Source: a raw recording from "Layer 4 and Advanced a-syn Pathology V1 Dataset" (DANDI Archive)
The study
Alpha-synuclein preformed fibrils (PFFs), which seed Lewy-like aggregates, were injected into mouse primary visual cortex (V1). Neuronal calcium was then imaged there in vivo, in Scnn1a-Cre:GCaMP8s mice at 3-6 months and in Thy1-jRGECO1a mice at a later stage.

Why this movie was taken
It is one of many recordings made to follow V1 activity after injection, here a visual stimulation run at 6 months. DG is read as drifting gratings; stimulus times are not stored. The file does not say whether this mouse received fibrils or was a control. Two-photon imaging shows GCaMP8s, targeted mainly to layer 4 excitatory neurons; it brightens when they fire and does not label aggregates. Left: fluorescence at fixed contrast. Right: dF/F in the same field against each pixel's 30th percentile in this clip, 0% (black) to +117% (white); fine speckle is noise and embossed edges are motion. The 59.6 s clip has 150 frames, 0.4 s apart, each averaging 4 raw 10 Hz frames (2-601 of 1500), so fast events are blurred. Frames are rigidly aligned, smoothed and downsized. Spatial scale is not recorded; orientation may be rotated or mirrored.

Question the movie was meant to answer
Which labelled cells change in calcium during the run, when, and are changes shared or independent?

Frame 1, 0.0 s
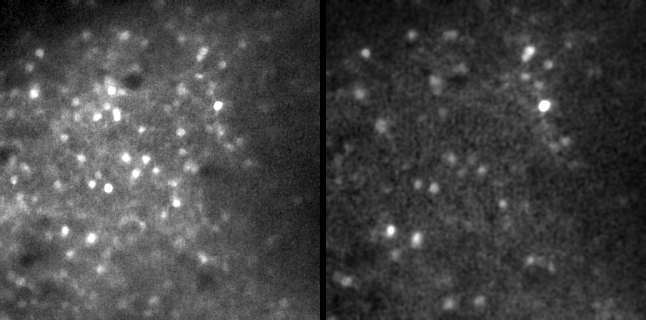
Layer 4 excitatory neurons of primary visual cortex are being filmed in a living mouse. In V1 generally, these cells receive thalamic input and pass it on, largely to layer 2/3, while local inhibition keeps firing sparse. Spikes open voltage-gated calcium channels, and the calcium that enters binds GCaMP8s and brightens it; pumps and exchangers then clear the calcium. Dozens of labelled somata sit in a diffuse glow, probably from dendrites, axons and out-of-focus cells, and the dark gaps are probably blood vessels. The run probably presents drifting gratings, so neurons tuned to different orientations could take turns responding, but stimulus times are unknown. Fibril-seeded synuclein might disturb this balance, yet neither aggregates nor this mouse's treatment can be seen here.

At the start, a minority of the neurons are already above their own baseline. One soma near the edge of the densely labelled region is strongly elevated, a pair at the opposite side and a cell or close pair near the first are clearly raised, and others are modestly so. Several somata that are bright in raw fluorescence barely register in dF/F, so their brightness probably reflects indicator level or steady calcium, not a current rise. The diffuse signal is itself about a quarter above its reference, in the vessel gaps as well, so a soma counts as active here only if it exceeds its surroundings. By that measure activity is sparse. One frame cannot show whether these cells share a drive.

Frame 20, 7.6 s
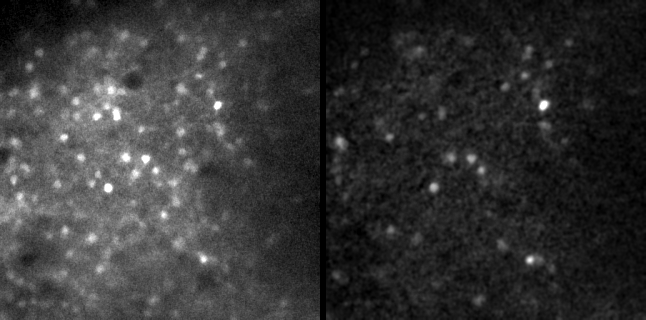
Activity passes from one small set of layer 4 neurons to the next, and the sets overlap. The pair raised at the start stays high to about 1.2-1.6 s and fades by 2.4 s. At 2.8-3.2 s a tight group beyond the edge cell brightens almost together, suggesting shared local input, while a central soma climbs from 1.6 s to a plateau at 3.2 s that holds until about 7 s. A second soma on the flank is up by 3.2 s and one near the lower vessel gap by 4.0 s. One of two adjacent central cells rises at 3.2 s but its partner only at 4.4-4.8 s, a cell at the field margin follows by 5.2 s, and a neighbour of the central two peaks at 6.4 s. By 7.6 s several are declining, but the cell near the vessel gap, the central soma and the edge cell remain strong. The indicator half-decays in about 0.2 s in fly neurons (PMC10060165), so seconds-long plateaus imply repeated spiking.

The diffuse signal also rises from about 2.4 s and drops abruptly at 7.6 s, below its starting level. The vessel gaps rise and fall with it by similar fractions. It may be light from active processes outside the imaged plane, or a focus or brightness shift, so it cannot by itself be read as shared input to these cells.

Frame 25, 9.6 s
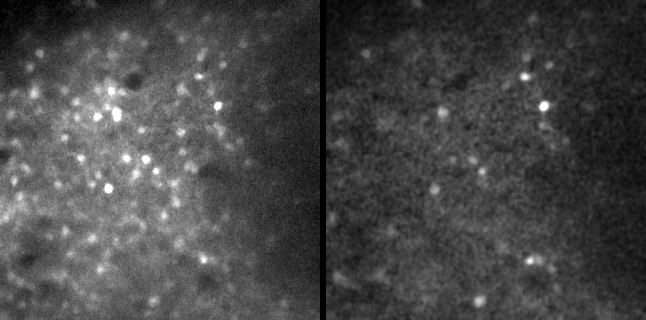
Activity passes to another small group of layer 4 neurons as some previous responders quiet down. A soma just beyond the persistently active edge cell, already raised at 3.2 s, climbs again from 8.0 s and stays high from 8.4 s, while a distant cell on the opposite side of the field rises almost in step. A third, in the upper cluster, lifts clearly only at 9.6 s. Meanwhile one of the two adjacent central neurons loses most of its signal within about a second, as expected when firing slows and pumps clear calcium; its partner fades more slowly. Their close neighbour and the cell by the lower vessel gap remain elevated, so proximity does not dictate timing.

The diffuse signal recovers from its 7.6 s low by 8.4-8.8 s, dips, then rises again. The vessel gaps and the sparsely labelled region share these changes, so their source cannot be placed in the processes of this plane. Several central somata fall as this signal rises, so they do not simply follow it. A new stimulus or phase favouring differently tuned cells could explain the handover, but spontaneous activity could too.

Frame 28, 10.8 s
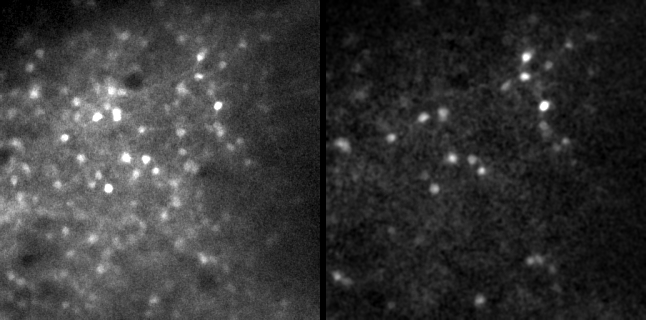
Layer 4 recruits a larger, loosely synchronous group while some earlier responders keep going. A soma next to the one that rose at 8 s starts climbing at 10.0 s and is among the strongest in the field by 10.4 s. A central neuron also rises at 10.0 s, peaks at about 10.4 s and stays high. Cells in the upper cluster and at the far margin follow at 10.4 s, and another cell near the cluster is clearly up only at 10.8 s. The spread of onsets over about 0.8 s suggests a common drive reaching cells with different tuning or thresholds.

The cell by the lower vessel gap fades meanwhile, and the persistent edge cell barely changes, so recruitment is selective. The diffuse signal holds through 10.4 s, then drops by about a tenth in one 0.4 s step while many somata stay bright. The vessel gaps and sparsely labelled region drop as much, so a focus or brightness shift, or fading light from processes outside the plane, could be responsible; it does not show that these cells' input stopped. Faint streaks beside active somata at 10.0-10.4 s are probably calcium-filled neurites; they do not establish connections.

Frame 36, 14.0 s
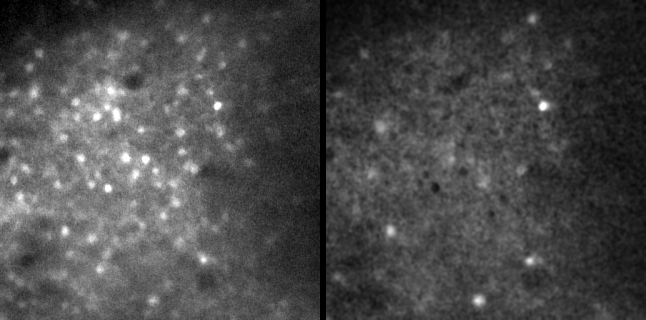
The group recruited at 10-10.8 s winds down over about two seconds, and a smaller set of layer 4 neurons takes over. The upper cluster loses most of its signal by about 12 s, but the strong pair beyond the edge cell still holds about half at 12.0 s and is nearly gone only by 13.2-13.6 s. A central trio falls to roughly half and keeps a clear residue through 13.6 s. The loosely shared but unequal decline suggests a common drive faded while some cells kept firing; the edge cell still stays high.

From about 12.8 s, a neuron at the far upper margin climbs, and a lower-field neuron, one of the pair active at the start, rises again. The cell by the lower vessel gap and the margin cell below it, both partly faded, also rise, suggesting renewed firing.

The diffuse signal, lowest near 11.2 s, recovers slowly and then jumps across the field between 13.6 and 14.0 s, after the new responders start. One recently active central soma stays near its own baseline, a dark spot within the brighter surround, so its own calcium does not rise. The vessel gaps and sparsely labelled region jump by the same 12-17%, so widespread activity beyond this plane and a focus or brightness shift are both possible; a grating or arousal change is not recorded.

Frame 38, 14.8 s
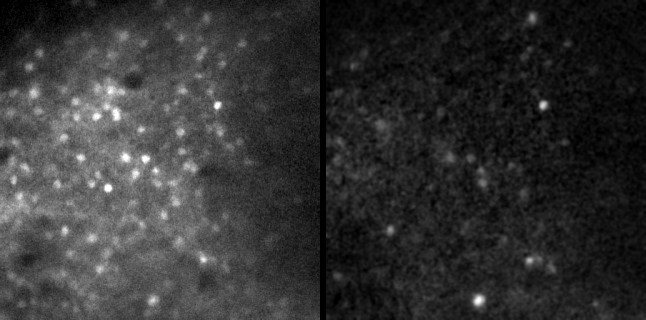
The diffuse surge ends almost as quickly as it began, while selected layer 4 neurons keep their calcium raised. The surge falls in two steps, at 14.4 and 14.8 s, back to about its level before the jump, still above its reference. The vessel gaps and sparsely labelled region fall with it by similar fractions. The fall therefore need not report input or inhibition in this plane, and a focus or brightness change fits as well.

The margin cell and persistent edge cell remain strong, the latter beginning to drop at 14.8 s, while the lower-field neuron starts to fade, suggesting slowing spikes. A few central somata stand out modestly by 14.4 s and persist at 14.8 s as the surrounding signal drops. They may have been recruited during the surge, although falling background also makes them easier to see. Beside the cell at the lower vessel gap, a weak neighbouring signal emerges, perhaps another soma or its processes.

The previously dark central soma now blends into its surroundings, its own dF/F nearly unchanged from 13.6 to 14.8 s. This supports the earlier reading that it sat near baseline while diffuse light rose around it.

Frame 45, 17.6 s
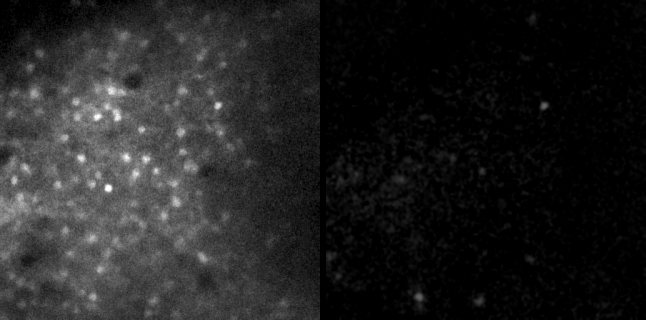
Layer 4 recruits one more brief group, then falls into the quietest state so far. An upper neuron lifts at 15.2 s; at 15.6 s a cluster soma flares, a central soma becomes clear and an adjacent pair at the field margin brightens. The cluster flare largely fades by 16.0 s, suggesting a short burst, whereas the pair lingers. Tissue motion at 16.0 s blurs this step, but these signals are still low at 16.8 s.

The long-active lower margin cell and the cells by the lower vessel gap also drop strongly by 16.8 s, as expected when firing slows and calcium is cleared. Even the persistent edge cell weakens, though it remains above baseline. One new lower-margin neuron is clear at 17.2-17.6 s, so the silence is not complete.

Neuropil rises modestly to 16.0 s, then falls, most sharply at 17.6 s. Shared drive probably waned, perhaps at a grating's end, but the sparsely labelled region darkens too, so a focus or brightness shift may exaggerate it.

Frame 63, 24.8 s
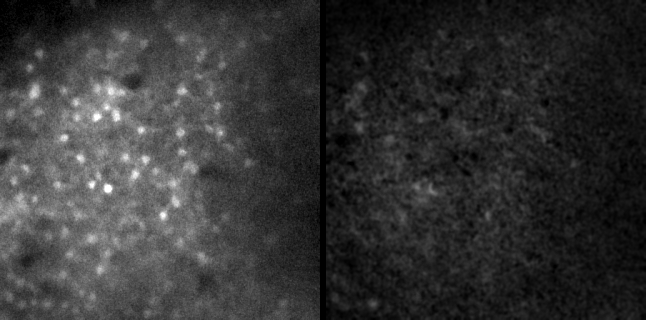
Layer 4 settles into a sparser, weaker state, and its most persistent responder finally winds down. The edge cell, already falling at the start of this interval, keeps tapering: it is still visible at 18.8 s, weakly up at 20.0 s and at baseline by about 21.2 s, then a dark spot in brighter surroundings at 24.8 s. This lasts far longer than indicator decay, so firing probably slowed gradually, through waning drive, adaptation or inhibition. The lower-margin pair fades too.

A small central soma becomes clear by 20.0 s and stays modestly raised through 23.6 s, while its bright neighbour remains a dark spot. Calcium therefore changes independently even in adjacent cells. Beyond the former edge cell, a different marginal neuron is active from 21.2 to 23.6 s, and one near the lower corner is clearest at 22.4 s. A neuron on the opposite flank lifts at 24.0-24.8 s. At 24.8 s the bright central neighbour also rises, but crescent-shaped edges suggest motion contributes.

The diffuse signal rises to 20.0 s, then falls and recovers repeatedly without matching surges in most somata. The sparsely labelled region varies with it, so shared input cannot be separated from focus or brightness shifts.

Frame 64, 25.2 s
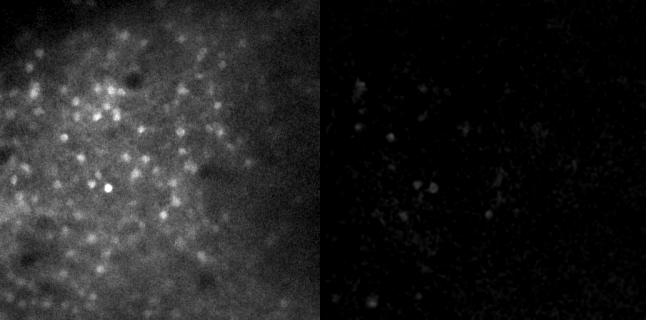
A small, scattered set of layer 4 neurons keeps its calcium raised while the diffuse signal around it collapses within 0.4 s. The bright central neuron and its small neighbour both stand just above baseline. The bright one now fills out as a whole soma with a slightly dimmer centre, as expected if the indicator is largely excluded from the nucleus. This supports a real calcium rise in that cell, where the crescent at 24.8 s left motion as an alternative. Modest signals also persist in a neuron to one side of this pair, in a lower central neuron, in two flank cells and in the lower-corner cell; the cell by the lower vessel gap is silent. They stand out mainly because the background fell, so they need not have been newly recruited.

Shared input may have stopped, leaving these cells' calcium to outlast it. However, the diffuse signal drops by 13-20% everywhere, including the vessel gaps and where labelling is sparse, so a focus or brightness shift probably accounts for much of it.

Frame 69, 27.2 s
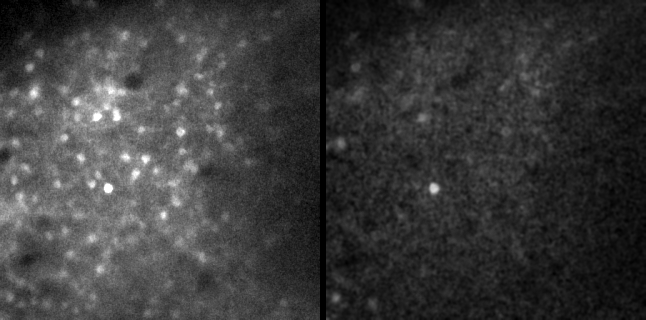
One central layer 4 neuron now begins to fire strongly, largely on its own. The bright central soma nearly vanishes in dF/F at 25.6 s, is a faint crescent at 26.0 s, then rises clearly at 26.4 s and is by far the strongest cell at 26.8-27.2 s. A climb over about 0.8 s suggests repeated spikes adding calcium faster than pumps remove it. Its small neighbour fades into the background meanwhile, so a focus shift is unlikely to explain the rise. The weak signal at 25.2 s was therefore at most a brief prelude, not the start of this response.

A cluster soma and a lower-corner cell lift modestly from 26.4 s and a margin cell from 26.8 s, whereas the lower central neuron fades after 26.4 s.

The diffuse signal is lowest at 25.2-25.6 s, recovers partly, then rises broadly at 27.2 s. The vessel gaps gain at least as large a fraction as most tissue, so this part is diffuse light or a brightness change that cannot be assigned to processes in the plane. The central neuron leads that last rise, so its own response is probably selective, perhaps to a preferred grating, though spontaneous firing is possible.

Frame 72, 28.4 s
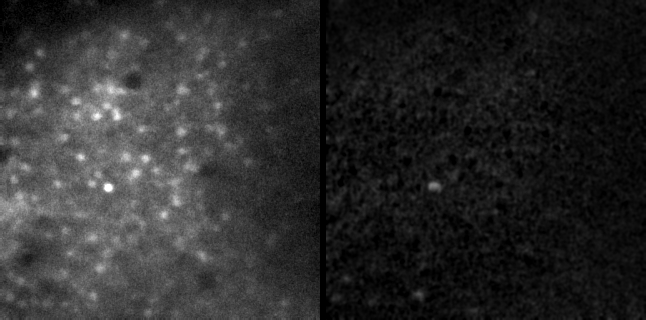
The central layer 4 neuron's burst winds down, and the small group active with it falls quiet. Its soma drops by about a fifth at 27.6 s, holds through 28.0 s and then falls clearly at 28.4 s, though still the strongest cell. Firing has probably slowed, leaving pumps and exchangers to clear the calcium. Its partly crescent-shaped outline at 28.4 s suggests motion also alters the signal.

The margin cell fades by 27.6 s and the cluster soma by 28.4 s, while the lower-corner cell is strongest at 27.6 s before declining. The lower-margin neuron that was active at 17.2-17.6 s becomes modestly visible again at 28.4 s, too late to tell whether its rise will last.

The diffuse signal stays raised through 28.0 s, then collapses at 28.4 s together with the central soma's main fall. The soma still stands well above its surroundings, so its calcium outlasts that collapse, but only its first small step leads it. Many somata become dark spots as the sparsely labelled region and vessel gaps also dim, so a focus or brightness shift probably deepens the collapse; active inhibition cannot be inferred.

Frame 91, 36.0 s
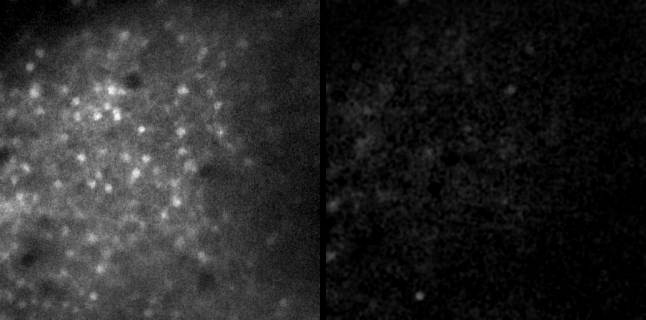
Two peripheral layer 4 neurons now carry most of the activity, while central cells respond only briefly. The lower-field neuron that reappeared at 28.4 s is clear by 29.6 s, strong at 30.8 s and still raised at 36.0 s, so its response does last, probably through repeated spiking. A lower-margin neuron climbs from 29.2 s, peaks at 32.0-32.4 s, peaks again near 34.4 s and has faded by more than half at 36.0 s; another cell along that margin joins from 33.6 s. Their overlapping but unequal responses fit partly shared drive or coincidence.

The central burst cell dwindles by 30.8 s and is a dark spot by 33.6 s, its raw brightness falling steadily to 36.0 s, also relative to its surroundings, as expected after calcium clearance. Its small neighbour and another central soma rise at 31.6-32.4 s, then largely fade by 33.6 s, again showing that adjacent cells act independently.

The diffuse signal stays very low from 29.6 to 33.2 s, jumps at 33.6 s and is patchily present at 36.0 s. It returns in the vessel gaps and sparsely labelled region too, so a field-wide change in light is involved, even if one flank gains slightly more. The two peripheral neurons rose without this diffuse signal.

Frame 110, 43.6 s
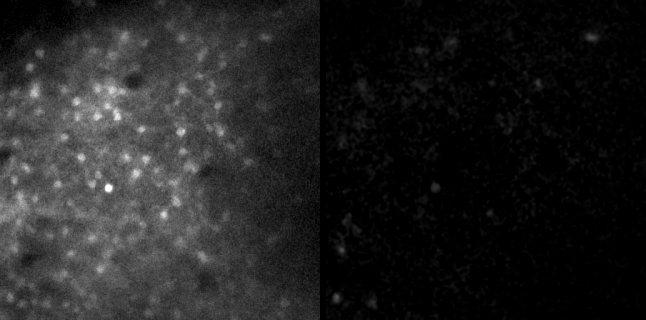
Layer 4 passes activity through scattered neurons again while one central cell builds a sustained response. The lower-field neuron largely falls silent by 37.2 s, as the diffuse signal collapses. The earlier central burst cell, dimmest at about 36-38 s, brightens in raw fluorescence from 38.4 s and stays strong from 41.2 to 43.6 s, suggesting continued firing. Its dF/F stays near zero at 38.4 s and becomes only modest later, so its reference level is high and black does not mean silent.

Two flank neurons rise modestly at 38.4 s. A neuron near the opposite margin then flares at 39.2 s, the strongest response of this interval, holds to 40.4 s and fades over the next two seconds. A lower central neuron follows at 41.2 s, so onsets are staggered. At 42.4 s light returns across the whole field, vessel gaps included, and gains most on one flank, where a nearby neuron peaks and a cell appears in the sparsely labelled region. Local input could explain the added flank signal, although uneven focus shift could contribute. By 43.6 s that signal has faded, while the new cell and a few lower-margin neurons remain raised.

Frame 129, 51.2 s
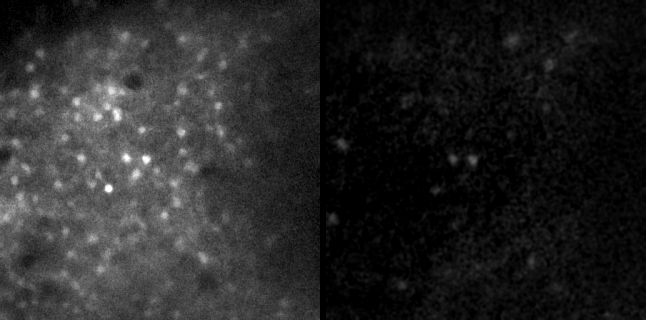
Layer 4 falls almost silent, then a brief shared episode leaves activity in a new small set. The margin cells fade by 46.0 s, when hardly any soma exceeds baseline. The earlier burst cell also nearly vanishes in dF/F, yet stays among the brightest in raw fluorescence, again suggesting that its sustained calcium has raised its own reference.

At 46.4-46.8 s the burst cell, a pair of neighbouring central neurons and a margin neuron brighten together amid a broad diffuse rise. They then diverge: the burst cell and one of the pair fade by 48.0 s, while the other central neuron and the margin neuron peak at 47.6 s and stay clear at 48.8 s, after the diffuse signal collapses. A lower central neuron joins them and has faded by 50.0 s. The faded neighbour returns weakly from 49.2 s and exceeds its partner by 51.2 s. So the pair can start together yet keep different time courses, probably through different tuning or local input.

At 50.0 s a cluster soma and its surroundings, including the nearby vessel gap, brighten while the rest stays dark, suggesting local activity, though uneven focus is possible. By 51.2 s this has faded and scattered upper neurons rise modestly. The earlier diffuse rise includes the vessel gaps and sparsely labelled region, so a focus or brightness shift may contribute.

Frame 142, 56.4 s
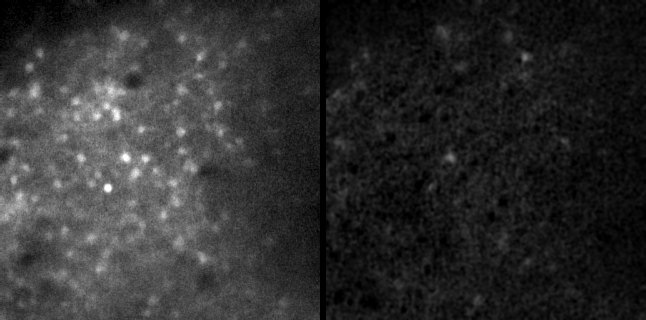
Two neighbouring central layer 4 neurons share several seconds of activity and then part ways. Both are raised at 51.2-51.6 s, but one dips close to baseline by 52.4 s while its partner peaks. Both are weak at 53.2 s, brighten together at 54.4 s and are nearly gone by 55.2 s. At 56.4 s only one is strong again, while its neighbour is dimmer even in raw fluorescence. Probably one resumed firing while the other's calcium was cleared; any shared drive therefore does not bind them.

The earlier burst cell becomes clear at 54.0-54.4 s and stays modestly raised. It remains among the brightest in raw fluorescence, so calcium probably stays high there between modest dF/F rises. A cluster soma appears only at 51.6-52.0 s, a lower-margin neuron lasts until 53.6 s, and the cell by the lower vessel gap is modestly active around 53.6-54.4 s.

Some central cells stay active while the surround is almost black from 52.0 to 53.6 s, so they do not need a diffuse surge. Diffuse light returns from 55.6 s, and by 56.4 s a few upper neurons rise with it while other somata remain dark spots. Shared input may be returning selectively, but the vessel gaps brighten about as much as the tissue, so a focus or brightness shift could contribute.

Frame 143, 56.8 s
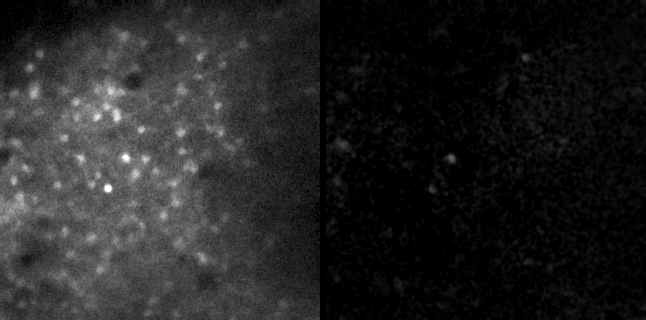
A few layer 4 neurons keep their calcium raised as the returning diffuse signal collapses within 0.4 s. The central soma that resumed at 56.4 s remains the clearest cell, slightly weaker but compact, so its response again outlasts the diffuse signal; its close neighbour stays near baseline. This supports selective drive to one of the two cells. The earlier burst cell remains only modestly raised and partly crescent-shaped, so slight motion could contribute even though its raw fluorescence is still among the brightest.

A neuron at the field margin now stands out from a faint smudge. It may be starting to respond, but falling background also exposes it. The upper neurons that rose with the diffuse signal fade with it, one leaving a weak residue, as expected if they shared a brief input.

The densely labelled region, the sparse side and the vessel gaps all dim by roughly 6-11%, so a focus or brightness shift could explain most of the collapse. Shared input may have lapsed too, but this step does not show it.

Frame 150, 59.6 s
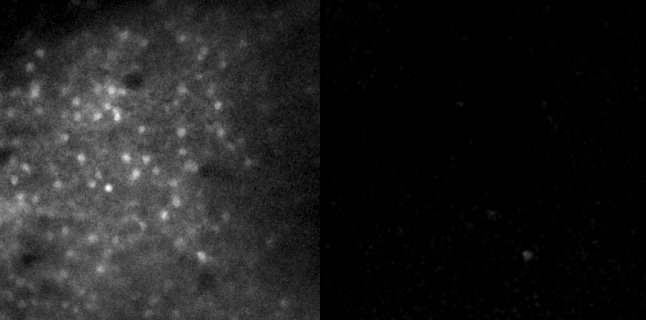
Layer 4 nearly falls silent again as the clip ends. The central soma dips in dF/F at 57.2 s while patchy diffuse light rises around it, recovers by 57.6 s, peaks at about 58.0 s and is still compact and clear at 58.4 s. It then fades to almost nothing by 59.2 s, its raw fluorescence falling too, as expected when firing slows and calcium is cleared. The possible margin response at 56.8 s does not develop.

The diffuse signal collapses by 58.4 s while this soma stays raised, so its drive is probably selective. At 59.6 s the neuron by the lower vessel gap brightens slightly, with a second lower neuron weakly up. The whole field also brightens in that frame, so most of the gain may not be theirs, and one frame cannot show whether they will keep firing.

Across the clip, responses are mostly staggered and cell-specific, with some loosely shared episodes. Bleaching or focus drift may exaggerate the late quiet, and the role of gratings or fibrils remains unknown.

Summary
Layer 4 excitatory neurons of V1 generally receive thalamic input, while inhibition keeps their firing sparse. Spikes admit calcium, GCaMP8s brightens, and pumps and exchangers then clear the calcium. In this movie, small, overlapping sets of scattered neurons took turns being active. Several cells were already raised at 0 s, and different groups followed at 2.8-6.4, 8-9.6 and 10-10.8 s. The last group wound down unevenly over 11-13.5 s. An edge neuron stayed high until about 14.4 s, then tapered to baseline by about 21 s. Brief diffuse rises, notably at 14.0 s, were shared in similar proportion by dense tissue, sparse tissue and vessel gaps, and many somata did not follow them.

After about 16 s activity was much sparser: roughly 10-28 somata stood more than 20% above their surroundings at most times before then, against 0-6 afterwards. One central neuron, also active at 2-9 s, responded strongly at 26.4-28.4 s, two peripheral neurons dominated at about 30-36 s, one near a margin flared at 39.2-40.4 s, and neighbouring central cells overlapped at 46.8 and 49-55 s before separating at 56.4 s. Fluorescence fell by about a quarter across the clip, everywhere, so bleaching, focus or brightness drift adds to the late quiet.

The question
The movie answers this partly. It shows which cells change and when: the edge cell (0-14.4 s, fading to 21 s), the cell by the lower vessel gap (about 4-16 s with a dip near 11 s, and modestly at 51-56 s), the central burst cell (2-9 and 26.4-28.4 s) and peripheral neurons (29.6-36 s) are clear examples. Most changes are staggered and cell-specific. Adjacent central neurons separate at 26.8 and 56.4 s. Some are loosely shared, as in the 2.8-3.2 s group, the 10-10.8 s recruitment and the 46.8 s episode. Diffuse changes are shared across the whole field, vessel gaps included, so they cannot be assigned to local input. Without stimulus times, visual responses cannot be separated from spontaneous activity, and without treatment information no fibril effect can be judged.

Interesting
1. The edge neuron stays at or near the display ceiling for about 14 s, then declines over some 6 s. This could be prolonged drive that wanes, intrinsic hyperexcitability or slow calcium clearance. I am confident of the time course, though fluctuations above the ceiling are hidden, and not of its cause. Unaveraged traces aligned to gratings, repeat sessions and targeted electrical recording would test it, with later aggregate staining of the same cell.

2. One central neuron stays among the brightest in raw fluorescence at most times, yet often shows little dF/F. It dims by about a third relative to its surroundings between 30 and 36-38 s, then recovers by 41 s, so part of its brightness is probably changing calcium, with a high reference hiding activity; strong expression may add to it. Confidence is moderate. A baseline from the full recording and a calcium-independent co-label would help.

3. Somata and the diffuse signal dissociate: cells stay active in dark surroundings at 29.6-32 and 52-53.6 s, and the field surges without most somata at 14.0 s. Neuropil activity in layer 2/3 of mouse V1 can be coherent across the cortical surface (PMC5519560), so the surges could be real input carried by processes outside the plane. Yet vessel gaps share them, and a spontaneous run from another mouse shows similar field-wide fluctuations, so gratings are not needed, and focus or brightness changes remain likely contributors. Confidence is low. Pupil and running records, focus tracking and a calcium-independent label would test this.

